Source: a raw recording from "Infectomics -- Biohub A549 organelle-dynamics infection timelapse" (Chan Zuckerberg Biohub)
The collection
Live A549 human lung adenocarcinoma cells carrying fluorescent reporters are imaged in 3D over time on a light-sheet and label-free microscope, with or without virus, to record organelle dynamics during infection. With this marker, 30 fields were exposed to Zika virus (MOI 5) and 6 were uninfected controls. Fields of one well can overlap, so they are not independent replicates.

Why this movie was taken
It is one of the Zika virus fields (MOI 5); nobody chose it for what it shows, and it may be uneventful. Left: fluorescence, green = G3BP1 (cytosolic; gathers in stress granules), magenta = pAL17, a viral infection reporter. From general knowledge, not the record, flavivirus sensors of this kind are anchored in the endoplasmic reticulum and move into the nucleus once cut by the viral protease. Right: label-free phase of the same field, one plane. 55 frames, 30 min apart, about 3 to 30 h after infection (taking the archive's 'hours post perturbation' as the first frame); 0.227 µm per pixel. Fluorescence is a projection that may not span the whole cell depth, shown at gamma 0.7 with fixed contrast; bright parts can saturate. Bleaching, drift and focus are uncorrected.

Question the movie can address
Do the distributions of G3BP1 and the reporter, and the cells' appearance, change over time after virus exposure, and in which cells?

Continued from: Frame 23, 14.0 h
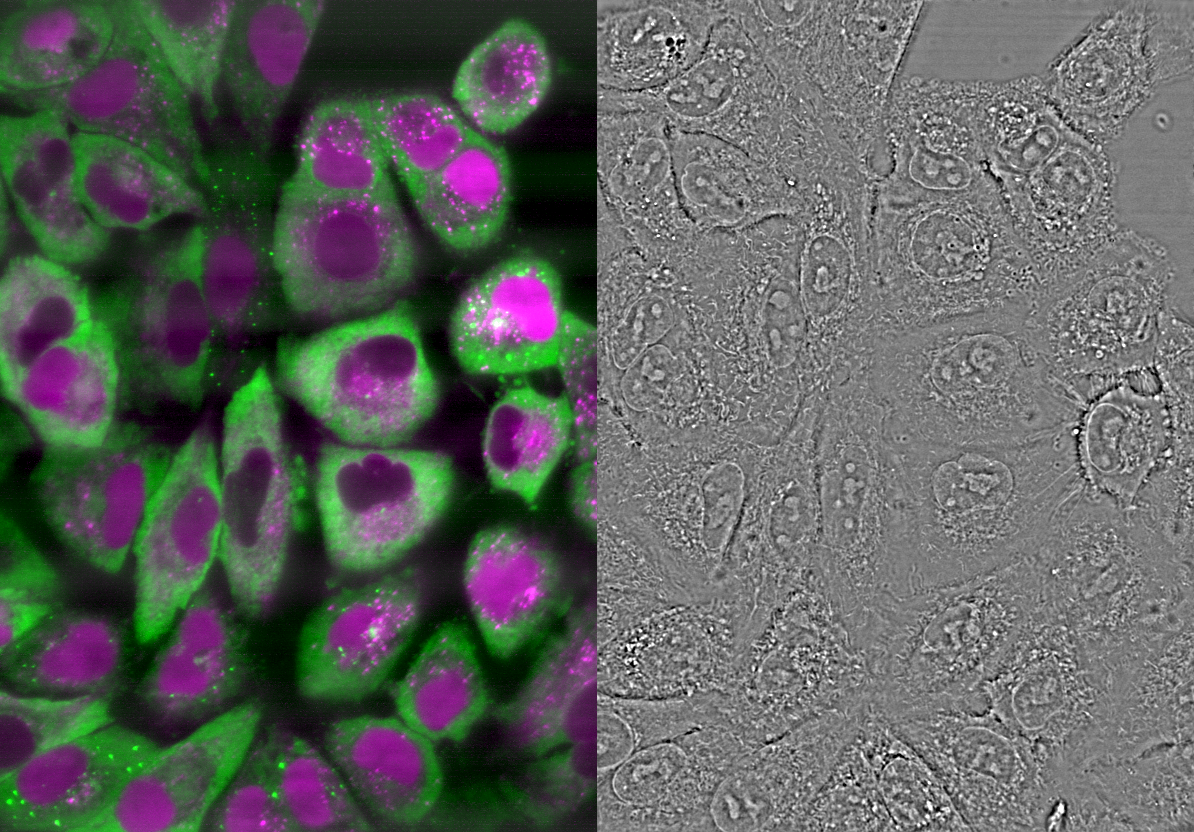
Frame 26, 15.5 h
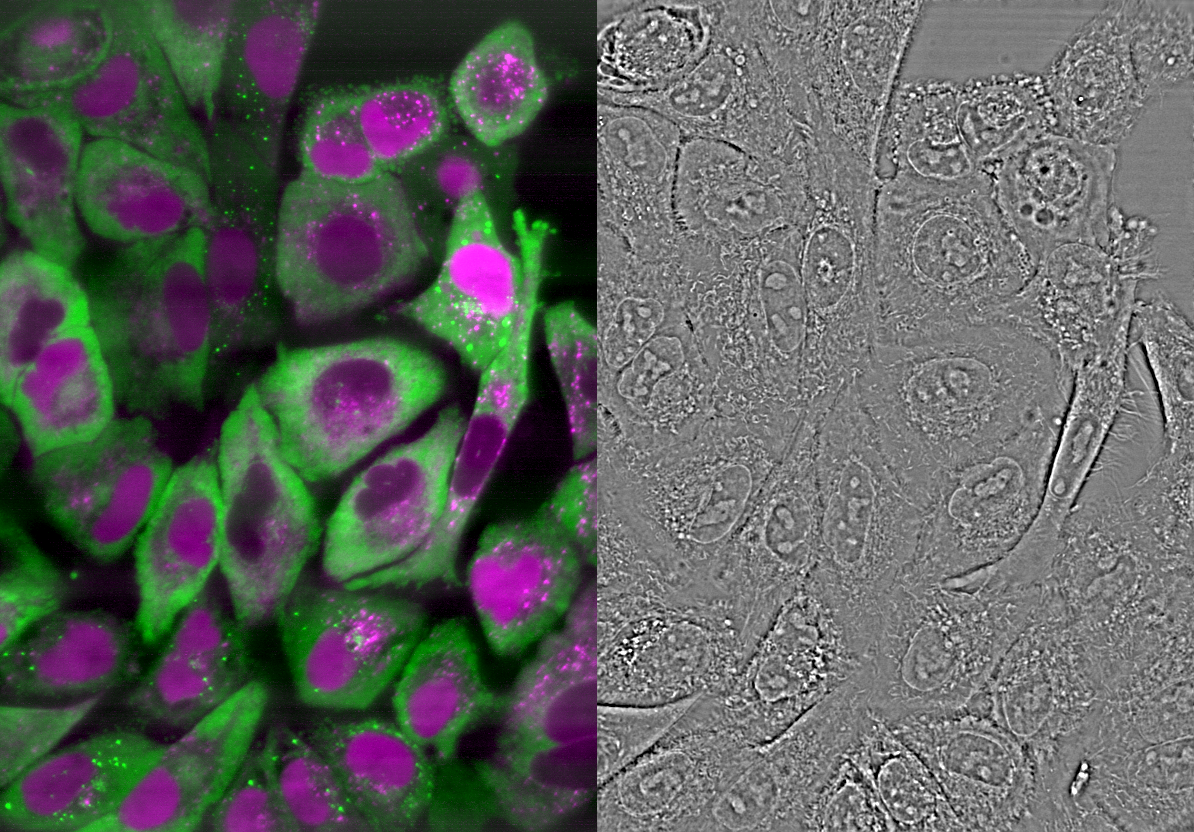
G3BP1 puncta are now most numerous in this field, while about two thirds of nuclei outshine their cytoplasm with pAL17, so reporter release and RNA-granule responses have become common together. Viral RNA accumulating until it trips PKR or RNase L would explain the sequence, though neither is measured.

The second infection candidate, beside the upper daughters, enters a crisis. Its cytoplasmic G3BP1 drops sharply by 14.5 h, vacuoles excluding both markers appear by 15.0 h, and by 15.5 h a swollen, vacuolated body surrounds a small, rounded nucleus with weakened pAL17. Membrane leakage, reversible swelling, or rounding up out of the imaged depth could each dim both markers, so death is not established. A top-left cell also shrinks within a vacuolated hollow and dims, with its nucleus still intact.

The reporter-rich cell takes a different course: its fine G3BP1 puncta give way to fewer, larger ones by 15.0 h, consistent with granule fusion, and persist as it elongates with a still-loaded nucleus. Its stress response thus outlasts its contraction.

The retracted neighbour re-extends long processes without dividing, so its contraction was motile reshaping rather than mitosis or death. Its nucleus stays dim.

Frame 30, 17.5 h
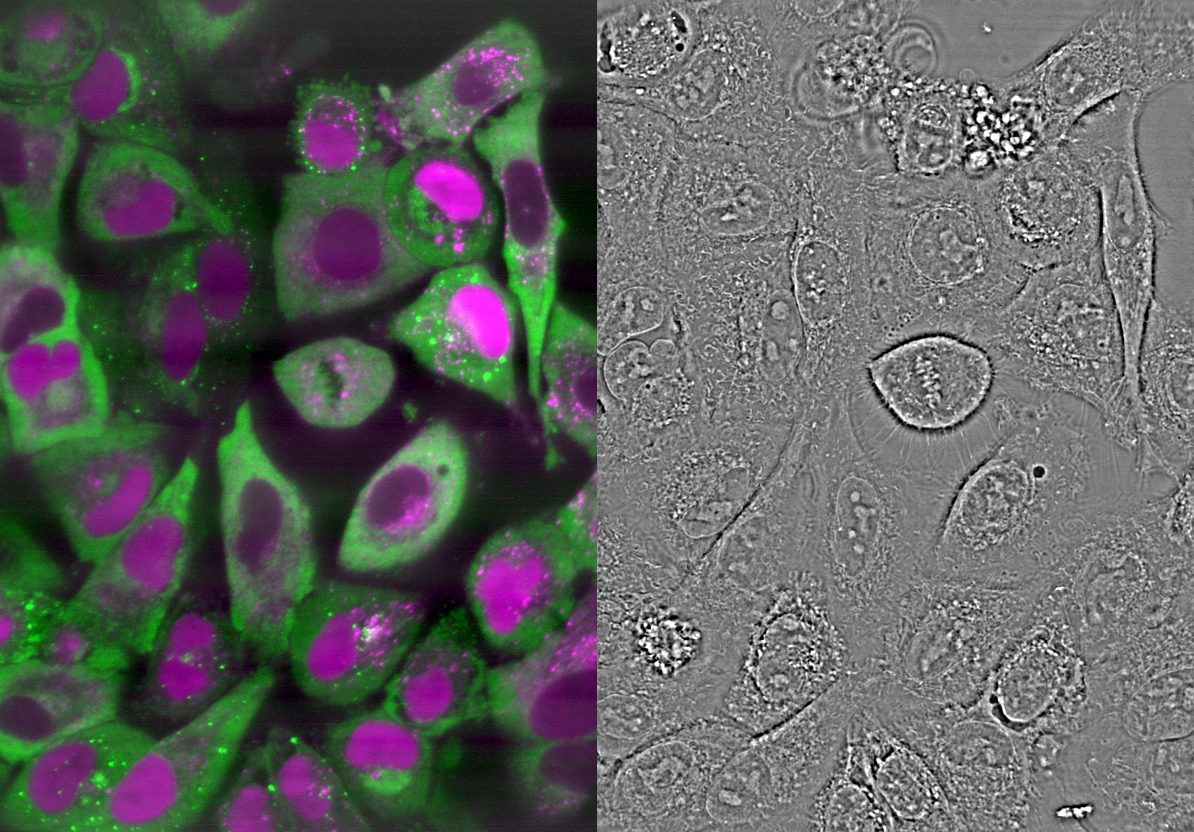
Death now appears in several cells, all with pAL17 shifted to the nucleus. A lower-left cell collapses into blebs by 16.5 h; one upper daughter and a weakly expressing cell at the upper edge follow by 17.0 h. Each nucleus had been about twice as bright as its cytoplasm, though none was among the brightest overall. Fragmentation within about 30 min suggests apoptosis; infection is a plausible cause, not a proven one. The surviving daughter carries G3BP1 puncta.

The second infection candidate survives. It regains cytoplasmic G3BP1 and a large, strongly loaded nucleus by 16.5 h, and most vacuoles clear by 17.5 h, so reversible swelling, or a shift out of the imaged depth, fits its earlier dimming. The reporter-rich cell keeps its loaded nucleus and coarse granules.

A second G3BP1 pattern emerges by 17.5 h: smooth crescents or caps against the loaded nuclei of a top-left and a bottom cell, distinct from scattered puncta.

A central dim-nucleus cell enters mitosis: pAL17 spreads over its blurring nucleus at 17.0 h, probably through envelope breakdown rather than cleavage, and chromosomes align by 17.5 h. The dim-nucleus neighbour contracts with blebs at 16.0 h, then re-extends and migrates upward past the reporter-rich cell.

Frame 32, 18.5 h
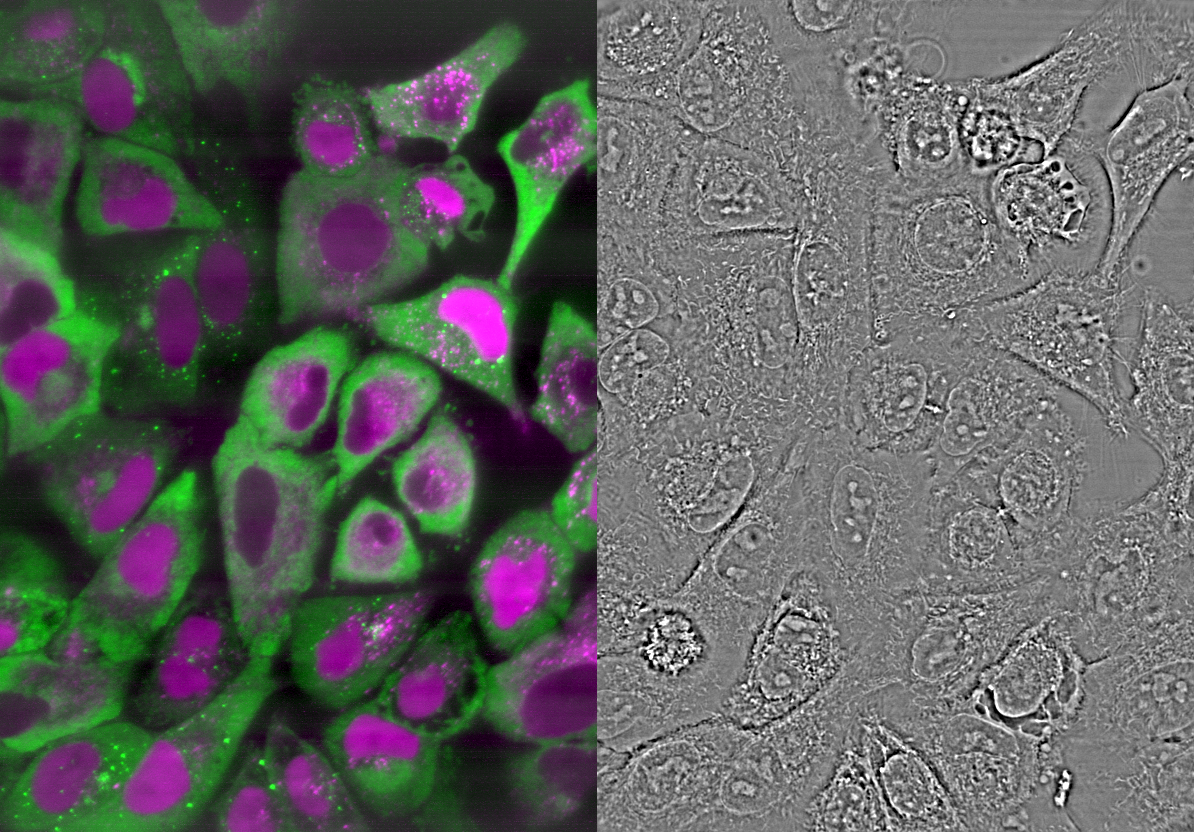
The second infection candidate suddenly contracts, keeping its reporter in the nucleus. Through 18.0 h it stays rounded with a large pAL17-loaded nucleus and small G3BP1 puncta, but by 18.5 h its nucleus has shrunk and its cytoplasm is lobed, vacuolated and strongly contrasted in phase. Regulated death is plausible, but its earlier recovery means commitment is unproven. The reporter-rich cell remains spread with a loaded, now curved nucleus; its coarse G3BP1 granules become fewer and smaller, suggesting partial disassembly.

G3BP1 caps beside loaded nuclei persist in the top-left and bottom cells and begin in two left-hand cells, so this lasting, one-sided pattern is spreading as scattered granules fade elsewhere.

Dim-nucleus cells keep dividing. The central cell goes from aligned chromosomes at 17.5 h to two daughters by 18.0 h, and the cell below rounds, aligns its chromosomes and divides by 18.5 h. Their re-forming nuclei are again dimmer than the surrounding cytoplasm, supporting the earlier reading that pAL17 mixing was mitotic envelope breakdown rather than protease cleavage. All four daughters keep G3BP1 diffuse, so division proceeds without visible stress granules.

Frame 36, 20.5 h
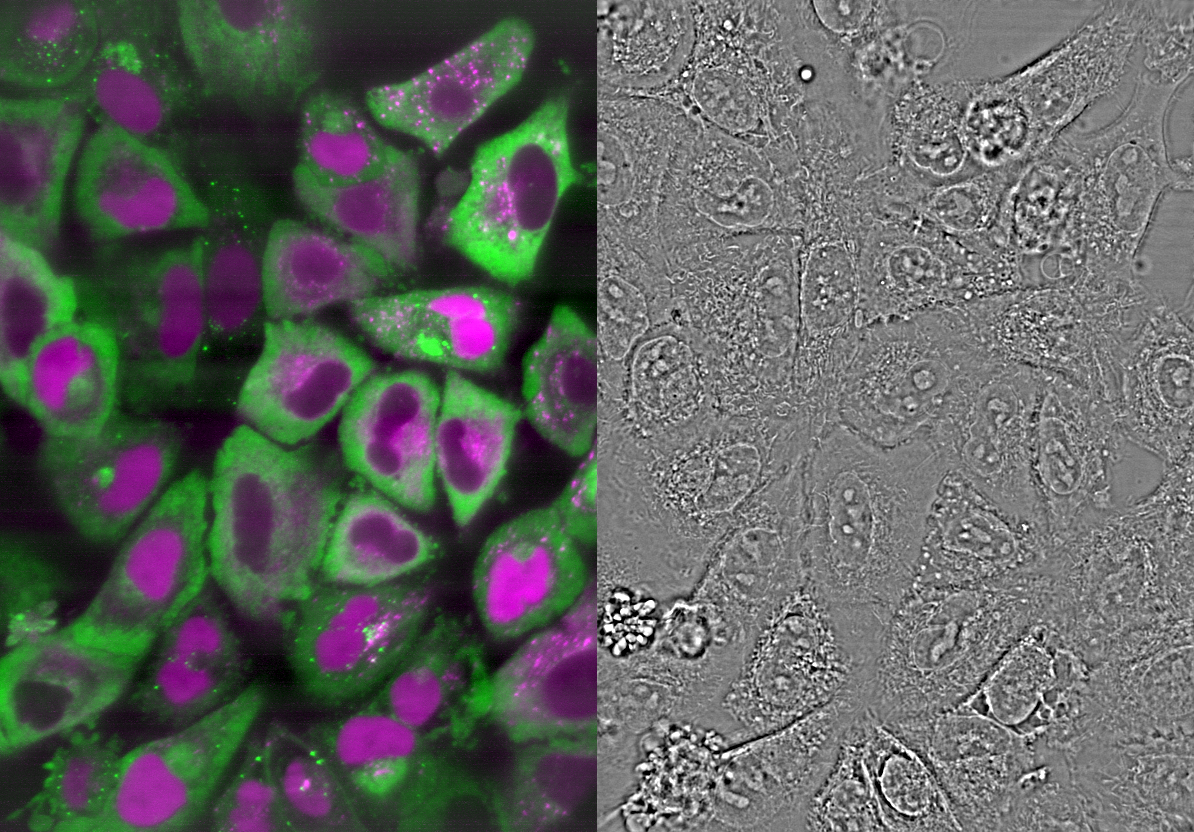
The second infection candidate now almost certainly dies. By 19.0 h its strong nuclear pAL17 and cytoplasmic G3BP1 have vanished, leaving faint fragments and a granular body in phase. Loss of both markers within about 30 min suggests rupture or fragmentation, and unlike its earlier dimming, no recovery follows by 20.5 h. Viral damage is plausible, but unproven.

Perinuclear G3BP1 assembly strengthens in several cells. In the reporter-rich cell, scattered granules give way to one large clump beside the nucleus by 20.0 h, probably through fusion or transport, and its loaded nucleus becomes bilobed by 20.5 h. A left-hand cell condenses a compact clump against its loaded nucleus by 20.0 h, and the right-hand cell's loaded nucleus develops a notch. Whether these assemblies are reversible stress granules is unclear.

A left-edge cell collapses by 20.0 h, and the granule-bearing bottom-left cell between 20.0 and 20.5 h, probably by apoptosis; the latter's nucleus held about twice its cytoplasmic pAL17.

The large cell beside the dying candidate aligns its chromosomes at 19.0 h and divides by 19.5 h. The central daughters flatten with dim, lobed nuclei and diffuse G3BP1, so outcomes remain strikingly cell-specific.

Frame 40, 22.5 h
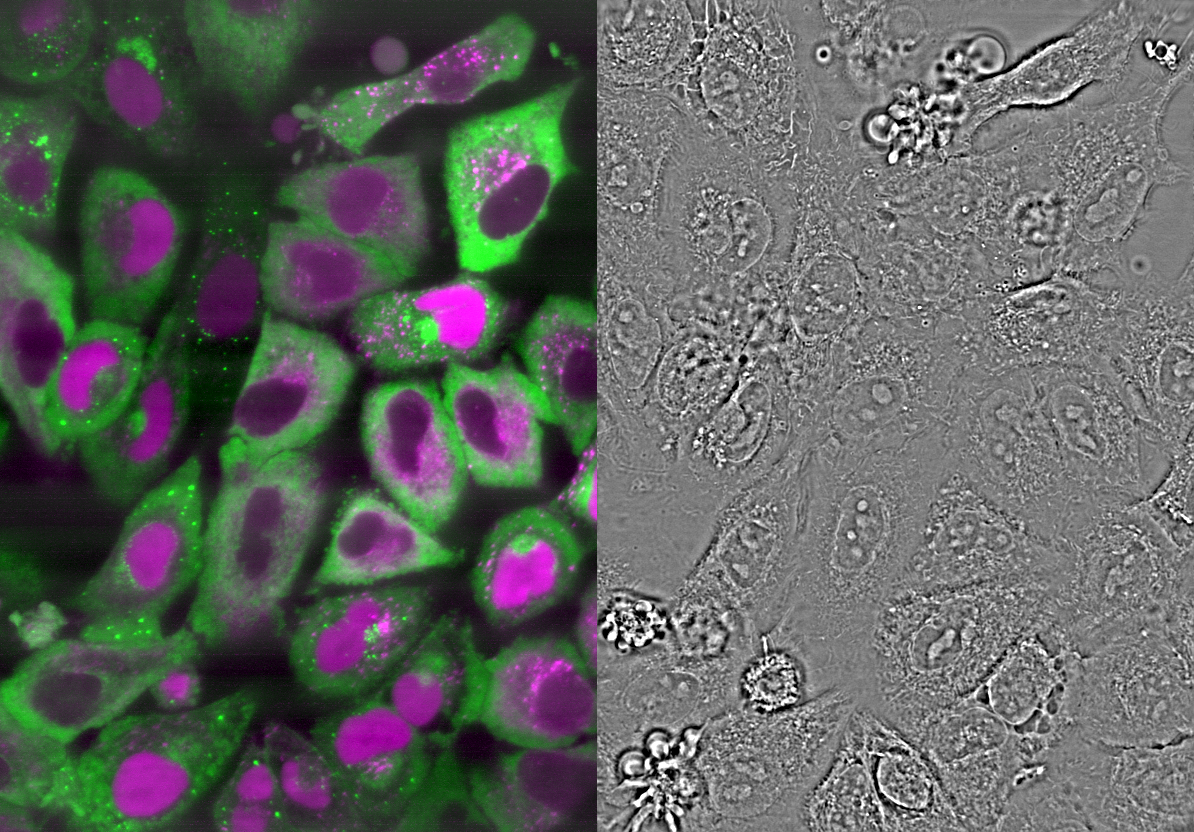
Cell death continues among cells whose nuclei hold more pAL17 than their cytoplasm. A weakly G3BP1-expressing left-central cell collapses into blebs and loses both markers by 21.0 h; an upper bright-nucleus cell and a lower cell with a bilobed nucleus follow by 21.5 h, the latter leaving a small, condensed pAL17 remnant. Collapse within about 30 min suggests apoptosis. This extends the association between reporter release and death seen in the earlier collapses, but many similar cells survive, so viral cause remains unproven.

G3BP1 puncta appear or multiply in several left-side and lower-left cells by 22.0 h, mostly with bright nuclei, as expected if replication increasingly triggers PKR; RNase L activation and stress from dying neighbours are alternatives.

The reporter-rich cell keeps its large G3BP1 clump tucked into an indented, loaded nucleus, so this assembly is more persistent than the early transient granules, and left- and right-hand cells hold similar ones. The central dim-nucleus daughters remain spread with diffuse G3BP1, consistent with absent or limited infection.

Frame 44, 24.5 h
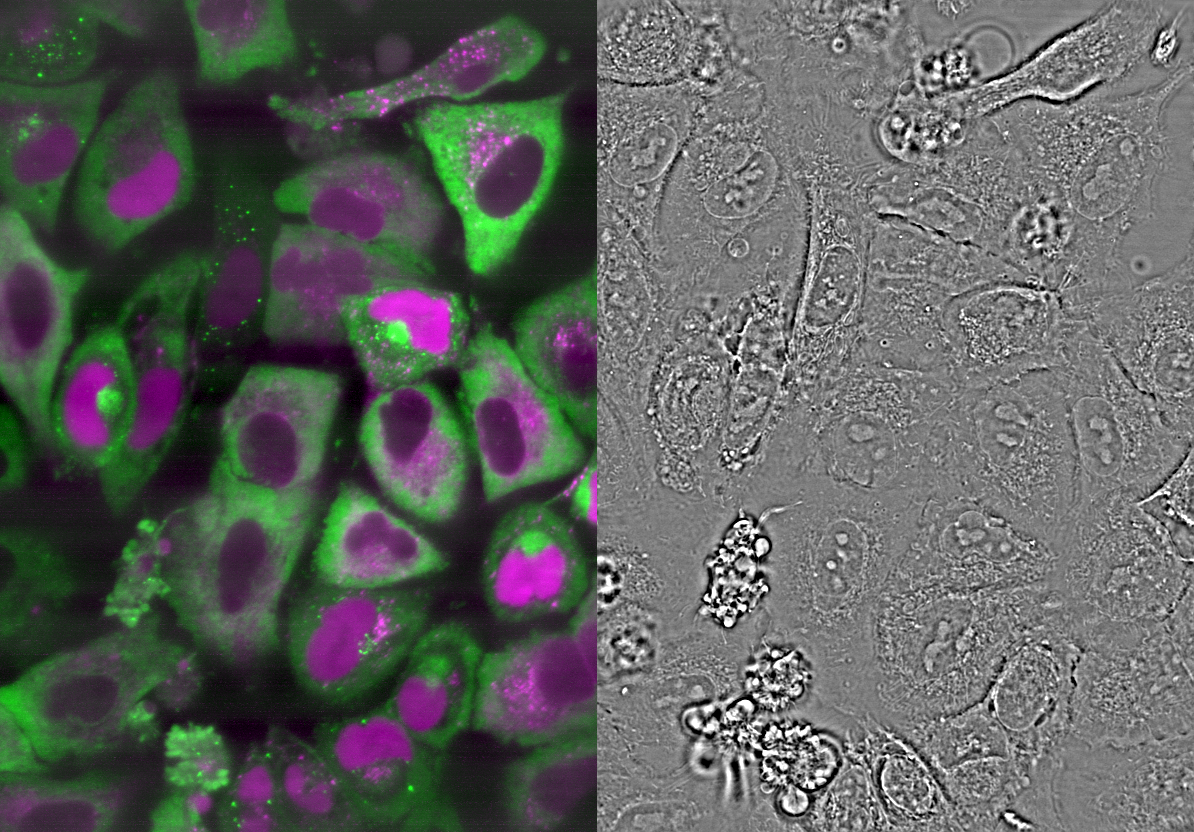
Cells combining G3BP1 assemblies with released reporter are now dying in sequence. A top-left cell with a long-standing G3BP1 cap on its nucleus contracts with blebs at 23.0 h and loses its markers there by 23.5 h. A lower-left cell collapses by 23.5 h and a bottom-left cell by 24.0 h, both bearing G3BP1 puncta. All three had pAL17-bright nuclei, so the association between reporter release, RNA granules and death strengthens. Apoptosis after heavy viral replication is plausible, though no caspase or viral RNA is measured.

Other bright-nucleus cells survive with G3BP1 gathered in a nuclear notch. The reporter-rich cell keeps its clump while shortening, and similar assemblies sharpen in a left-hand cell and a right-hand cell. In other cells, Zika replication compartments move, merge and gather beside the nucleus (PMC10754076), and G3BP1 lies with viral double-stranded RNA (PMC6613768), so these may be G3BP1 near replication sites rather than ordinary stress granules; that is a guess.

Granules need not be fatal: an upper-left cell largely disperses its clumps and stays spread. The central dim-nucleus cells still keep G3BP1 diffuse.

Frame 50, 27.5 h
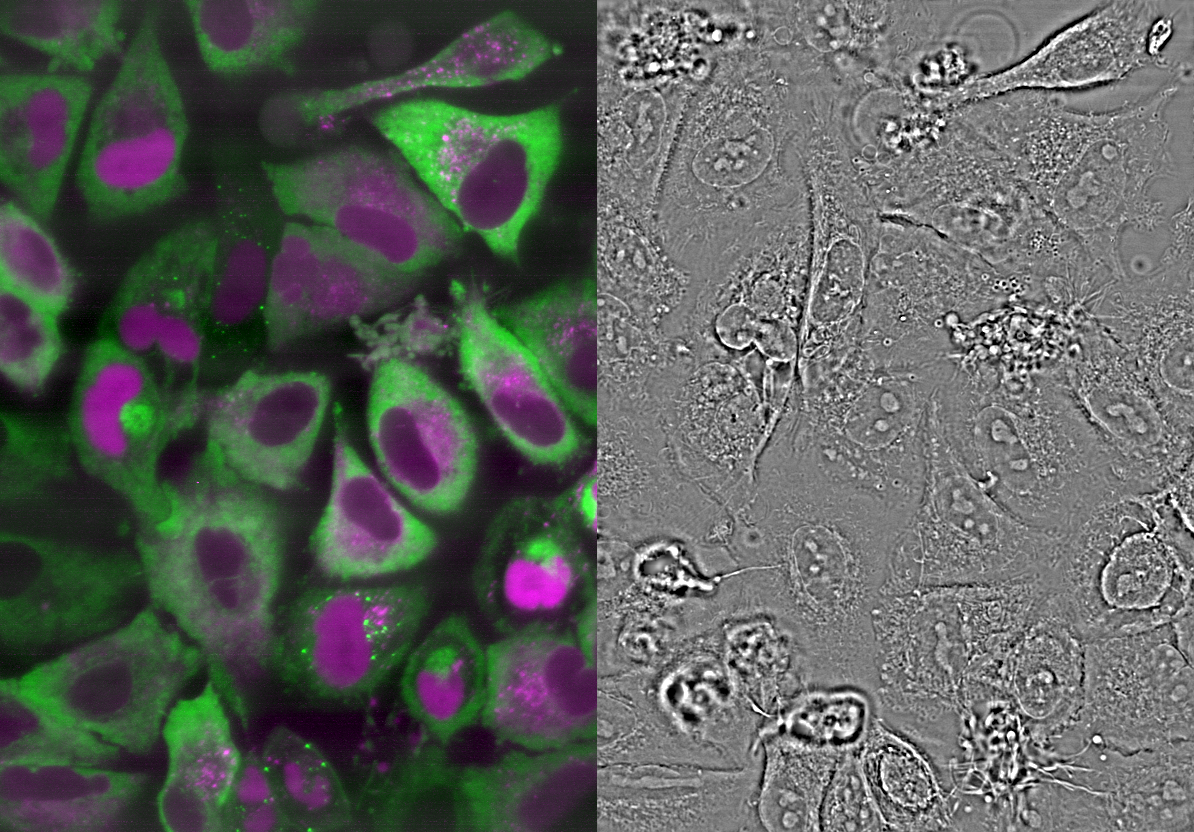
The reporter-rich cell, the movie's longest-followed infection candidate, finally dies. It keeps its loaded nucleus and its G3BP1 clump in the nuclear notch through 25.0 h, then by 25.5 h is a blebbed ball in which the nuclear pAL17 has largely gone and both markers are mixed. The nuclear barrier has therefore failed and the G3BP1 assembly has dispersed or been lost. The ball breaks into separate blebs from 26.5 h. Slow reporter release with abrupt collapse fits apoptosis after prolonged infection, though neither is measured directly.

A bottom bright-nucleus cell collapses by 26.0 h and the puncta-bearing top-left corner cell by 27.5 h, extending the association between these states and death. Timing still varies: left- and right-hand cells keep their G3BP1 clumps beside loaded nuclei, and G3BP1 puncta multiply around the pAL17 cluster in a lower cell.

A left-edge dim-nucleus cell rounds and divides by 26.0 h, while the central dim-nucleus cells keep diffuse G3BP1, consistent with little or no infection.

